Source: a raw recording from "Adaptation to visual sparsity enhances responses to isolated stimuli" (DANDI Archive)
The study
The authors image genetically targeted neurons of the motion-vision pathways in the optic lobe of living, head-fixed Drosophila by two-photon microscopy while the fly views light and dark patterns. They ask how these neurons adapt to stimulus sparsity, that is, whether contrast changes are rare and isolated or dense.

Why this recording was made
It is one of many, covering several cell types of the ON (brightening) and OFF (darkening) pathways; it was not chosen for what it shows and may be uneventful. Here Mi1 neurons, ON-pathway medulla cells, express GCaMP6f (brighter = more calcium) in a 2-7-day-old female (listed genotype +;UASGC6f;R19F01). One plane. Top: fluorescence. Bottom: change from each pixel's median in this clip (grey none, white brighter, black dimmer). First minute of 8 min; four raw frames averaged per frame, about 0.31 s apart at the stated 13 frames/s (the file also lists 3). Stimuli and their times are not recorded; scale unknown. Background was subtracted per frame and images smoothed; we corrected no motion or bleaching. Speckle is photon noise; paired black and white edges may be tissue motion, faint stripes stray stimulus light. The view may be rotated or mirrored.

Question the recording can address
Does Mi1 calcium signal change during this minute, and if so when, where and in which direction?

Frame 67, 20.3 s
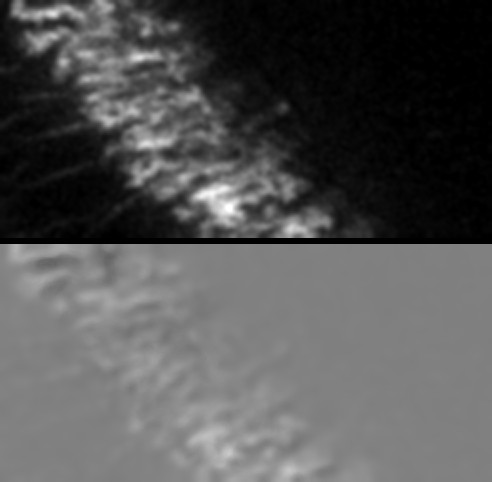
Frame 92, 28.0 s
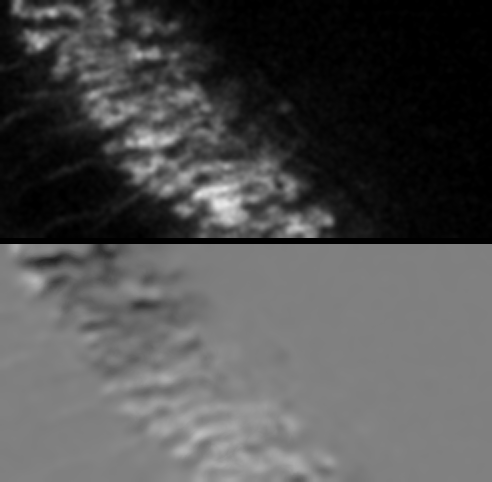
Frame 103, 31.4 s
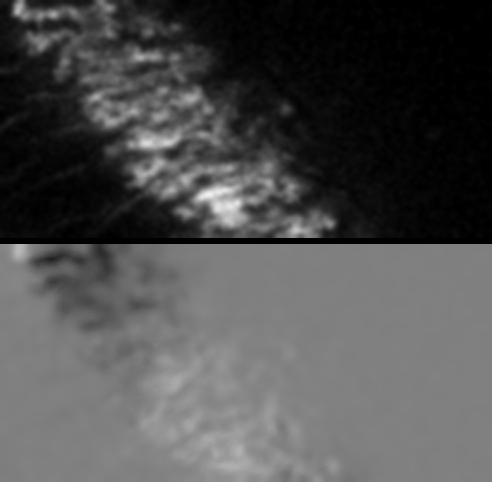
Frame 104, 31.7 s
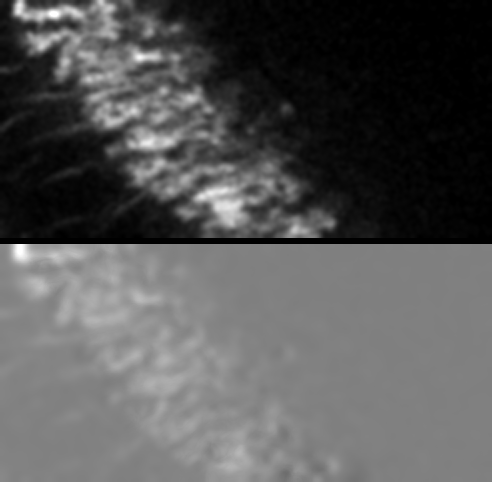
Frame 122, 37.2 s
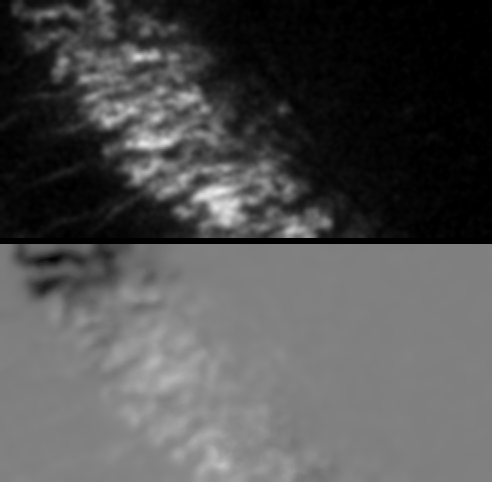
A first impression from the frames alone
Sharp Mi1 responses sweep along the columns in alternating order, at alternating intervals of about 5.8 and 6.2-6.5 s. Seen: the cluster side leads near 13.2, 25.5, 37.5 and 49.8 s; the thick-branch end leads near 19.7, 31.7, 44.0 and 56.0 s. Two successive intervals sum to about 12.2 s. A second Mi1 fly keeps the same times and order. Known: medulla columns are retinotopic. Inference: a bright feature crosses the visual field back and forth, and this patch views a point off the midpoint of its path. The order would therefore give a rough retinotopic axis for the band without a stimulus log. Each crossing spans only one or two frames, so its speed is poorly resolved. If the other listed rate (3 frames/s) were correct, all intervals would be over four times longer.

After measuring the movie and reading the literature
Fly visual activity sweeps in alternating directions
About every six seconds a roughly half-second wave of activity crosses a strip of fly visual cells, usually reversing direction from one wave to the next and keeping the same times in two flies, most simply because something on the screen was swept one way and then the other.

Mi1 cells form a column-by-column map of what the fly sees, so a moving feature should light up neighbouring columns in turn. This recording shows that, most clearly after about 19 s. In seven of seven events from 19.7 to 56.3 s the order along the band has the sign expected of waves that reverse each time; the order is significant in five of the seven by one timing method and six by another. Most crossings take about 0.3 to 0.55 s. Intervals alternate between about 5.6 and 6.4-6.9 s.

Some results go against a tidy picture. The 13.2 s event is too small to pass an amplitude cut, 7.4 s shows no order in this fly, and 49.8 s is only weakly ordered in both Mi1 flies. Ordered rises also turn up in non-event windows and in two late clips, so no single event is proof.

The repeat is what carries the claim. A second Mi1 fly has nine waves, nine of nine with the expected sign and eight significant. Applied unchanged to a Tm2 fly, the same clock gives eight of nine signs; the alternation score beats every time shift tested in main and in Tm2. L3 has four clear sweeps, but at other times and in the order + - - +; the late Mi1 and Tm1 clips do not follow the clock. So the claim covers two Mi1 recordings and one Tm2 recording, not the dataset.

The pixels themselves are sound: shifts are small and not locked to events, no frames repeat, and the wave is visible by eye. Averaging four raw frames blurs timing, and a row scan adds a fixed lag, but neither can reverse an order. This is one plane and the first minute only.

The cause is inferred, not seen. A bar or edge swept alternately across the screen, at the start of the recording, explains the order and the shared clock; full-field flashes predict one constant order, and a near-simultaneous event at 4.3 s shows the contrast. A single feature shuttling at constant speed is less likely, because it would travel ten or more band lengths between passes. Paired amplitudes in fly 2 hint at several sweep types, but main and the waveform test do not support this.

The nearest paper opened, PMC13211874, images Mi1 with the same indicator and opens its T4/T5 recordings with edges moving in four directions. The source paper could not be read beyond its abstract. The finding is real, useful for reconstructing an unrecorded stimulus, and expected biology.

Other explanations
1. One bright feature moving back and forth at constant speed (first reader): fits order and intervals; disfavoured by crossing time against interval, not excluded. About 0.15.
2. Full-field flashes with fixed latency differences along the band: predict one constant order; contradicted by opposite significant orders within each fly. Below 0.03.
3. Spontaneous waves or behavioural state: no reason for shared times in two Mi1 flies and a Tm2 fly. Below 0.02.
4. Motion, scan lag, stray light, frame averaging: shifts are small and not event-locked; row-scan lag is fixed in sign and under 0.08 s; averaging blurs order but cannot reverse it. Below 0.02.
5. Identity of the sweeps (light/dark bars or edges, or four directions): not separable. Tm2 is strong at 44.0 and 49.2 s and weak at 32 and 37 s, opposite to fly 2's Mi1, but it is also strong at 7.7 and 56.3 s and silent near 25.5 s, which goes against a simple light/dark assignment.

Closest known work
Nearest: PMC13211874 (opened, passages). Same: GCaMP6f two-photon imaging of Mi1, retinotopic input stated; T4/T5 recordings always started with ON and OFF edges moving in four directions for ROI selection. Differs: edge start block described for T4/T5, at 20 degrees/s; no order along the Mi1 array in the passages read.
PMC8371135 (opened, passages): bars used to map and align receptive-field centres in Tm9 and others; other cells, known stimulus.
PMC6823504 (opened, passages): Mi1 at about 13 Hz with sub-frame timing; full-field stimulus and other indicators.
PMC10673857 (opened, passages): Mi1 and lamina calcium responses to expanding discs.
LEFT AS NEW: only that this unlogged recording contains such a sequence and its band axis can be ordered from it. The biology is known.

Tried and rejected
Strict four-event (24.4 s) cycle: not supported by main or by waveform correlation. Column spacing by autocorrelation, to get degrees per second: no clear peak. Polarity from Tm2: inconsistent. L3 as a replicate on the same clock: fails, 5 of 9. My first draft said Tm2 matches Mi1 times only partly and that late clips show no ordered rises; a check corrects both. My first draft also said the order matched at every shared event; main at 7.4 s has no order and 13.2 s is below the cut. Not possible here: unaveraged frames, all 8 min, stimulus file.

